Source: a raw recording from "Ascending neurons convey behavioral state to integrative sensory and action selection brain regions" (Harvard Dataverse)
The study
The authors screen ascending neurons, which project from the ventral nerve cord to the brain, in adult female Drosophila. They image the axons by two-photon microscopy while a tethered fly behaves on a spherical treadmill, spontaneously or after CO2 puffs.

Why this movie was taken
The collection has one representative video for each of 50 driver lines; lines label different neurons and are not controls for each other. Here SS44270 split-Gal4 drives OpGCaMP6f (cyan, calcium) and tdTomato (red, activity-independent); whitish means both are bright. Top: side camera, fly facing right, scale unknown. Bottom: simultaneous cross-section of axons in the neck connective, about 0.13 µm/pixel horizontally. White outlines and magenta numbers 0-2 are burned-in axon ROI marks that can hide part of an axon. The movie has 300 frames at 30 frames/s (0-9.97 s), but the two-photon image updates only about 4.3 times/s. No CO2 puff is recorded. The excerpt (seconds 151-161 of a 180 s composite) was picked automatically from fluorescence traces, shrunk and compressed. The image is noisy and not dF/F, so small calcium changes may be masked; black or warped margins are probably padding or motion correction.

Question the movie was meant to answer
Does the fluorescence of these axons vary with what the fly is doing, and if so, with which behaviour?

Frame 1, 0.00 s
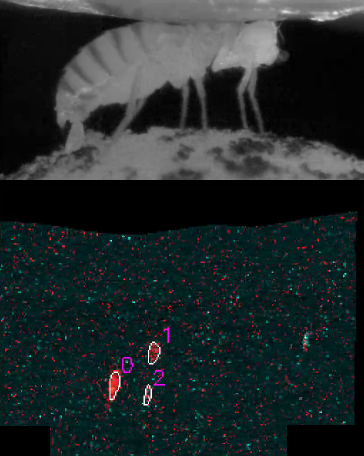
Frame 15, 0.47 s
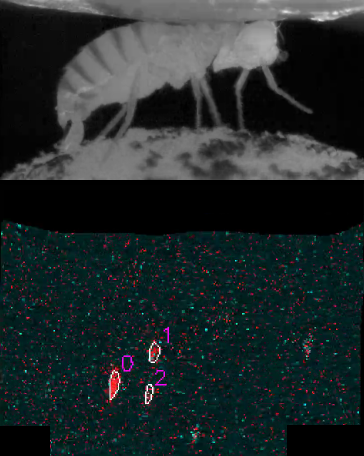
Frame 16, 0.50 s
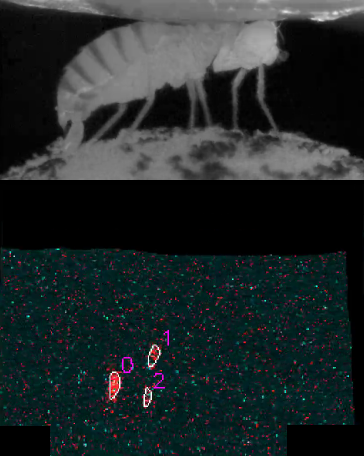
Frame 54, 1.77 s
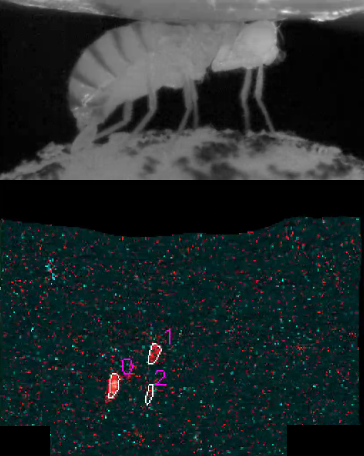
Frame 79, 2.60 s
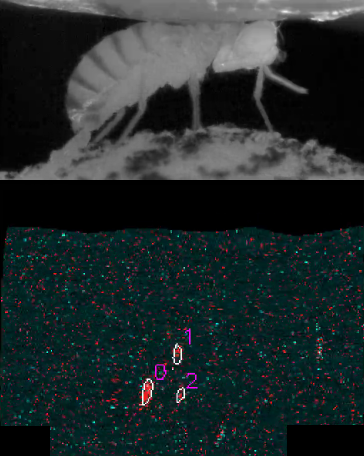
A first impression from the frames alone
Oval, narrow-necked structure held at the abdominal tip throughout standing and walking. Frames: a pale structure is at the abdominal tip at 0 s. It has a smooth oval outline with a narrow neck at 2.83, 6.9 and 8.1 s, and stays with the abdomen while the ball rolls several body segments past, apart from periods when the hindlegs hide it. It changes tilt but is not released. Inference: a partly expelled egg retained at the genital opening would fit the shape; an extruded ovipositor or prolapsed tissue are alternatives. If it is an egg, the fly is walking with one for at least 10 s, and reproductive-tract stretch or an egg-laying state could drive these axons. The background does not mention such a state, so this fly might not represent the line's usual behavioural tuning.

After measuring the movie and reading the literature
Tethered fly walks with probable egg protruding
In one ten-second clip of one fly, an egg-sized oval, most likely an egg, sticks out at the genital opening whenever the tip is uncovered, while the fly stands and walks; the recorded nerve fibres do not simply follow its presence.

Not testable here: no release, close-up, longer video or second SS44270 fly was available. What is seen is an oval; that it is an egg, and any cause of axon activity, are inferred.

The oval is present in one of five movies. In that movie it shows in 47 of 60 sampled frames, three of them less certain, and is covered in the other 13 by hindlegs or a curled tip. It hangs by a narrowed base from the underside of the abdominal tip, separate from a pointed lobe behind, and tilts between 47 and 82 degrees while the ball moves past.

Its size suits an egg: 29-36 pixels exposed length and about 16 pixels width, or roughly 0.39-0.47 by 0.21 mm if the ball is 10 mm, as in the lab's earlier protocol. Egg lengths in this species subgroup average 0.4-0.6 mm. The length varies by a fifth, so rigidity is not proved and an extruded ovipositor or prolapse remains possible. An egg, partly expelled or undetached, is about 90% likely. The grey side view is a plain camera image, not a projection or average. Cropping, shrinking and compression limit detail but could not create a body-attached oval in one movie of five. The excerpt was chosen from fluorescence traces, so it cannot say how long the state lasted, and it favours axon events.

The axon claim is weaker. Both bright ROIs were lowest before 3 s with the oval exposed, nearly doubled at 3.75-5.3 s, and were intermediate in later walking; red fell slightly. A tonic stretch signal does not predict this. The peak overlaps a bout with hindlegs drawn back under the tip, but ROI 1 was already raised at 3.3 s and a second such bout had little rise before the clip ended. Movement correlation was modest (0.41). One window cannot separate grooming, walking and attempts to remove the egg. The authors did not include ascending neurons with major abdominal-ganglion innervation.

No passage found in the paper mentions eggs or mating state. Nearest known is PMC10244180, where incomplete egg expulsion in flies mounted ventral side up coincides with uterine sensory activity. What remains new is only that, in one fly, the probable egg stays out during walking on a ball. The practical point is modest: the fly's reproductive state should be checked in the full video before its hindleg or abdominal behaviour is taken as typical.

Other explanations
Extruded empty ovipositor or prolapsed tissue (about 7%): right position; the 20% length variation is compatible with it; the egg-like oval and steady width speak against. Adhering debris or ball foam (about 2%): smooth outline, egg size and genital attachment speak against; not excluded optically. Drop, leg, wing or normal anatomy (about 1%): hindlegs are visible separately in many frames, and four other flies lack it. For the axon signal: hindleg or abdominal-tip action, walking or general movement all fit. The peak at 3.75-5.3 s falls within a hindlegs-back bout, but ROI 1 was already raised at 3.3 s, values also rose during walking, and the second hindlegs-back bout (from about 9.5 s) had little rise by 9.97 s.

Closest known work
Nearest: PMC10244180 (opened, passages). Same: an egg partly out in a restrained Drosophila; incomplete expulsion events in which the egg enters the extruded ovipositor and retreats, with uterine PU sensory axons active meanwhile; detachment and ovipositor grooming after expulsion. Differs: flies were mounted ventral side up; here the egg stays out during walking on a ball and different, ascending axons are recorded. Left as new: only the persistence of a protruding egg during walking in one fly of this dataset. PMC10356611 (opened, passages): head-fixed flies walk and lay on an agarose wheel under two-photon imaging; no passage found on an egg carried while walking. PMC10713638 (opened, passages): abdomen curling while walking away and terminalia grooming after expulsion. PMC6549446 (opened, passages): egg pushing and expulsion. PMC9992389 (opened, passages): egg length. PMC6197219 (opened, passages): 10 mm ball. PMC4425497 (not opened): ovipositor extension circuits.

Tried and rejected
Threshold widths failed where the oval overlaps ball or legs (frames 9 and 240; 4 of 12 frames) and were dropped. My earlier remark that the oval lies nearly flat at frame 258 was by eye and not measured; it is withdrawn, the measured range being 47-82 degrees. ROI filling from white outlines lost or merged outlines, so fixed boxes were used; two panels with registration shifts (2.6, 3.07 s) gave false dips and were left out. Searches for a stuck or protruding egg found no direct report; the last search was refused.

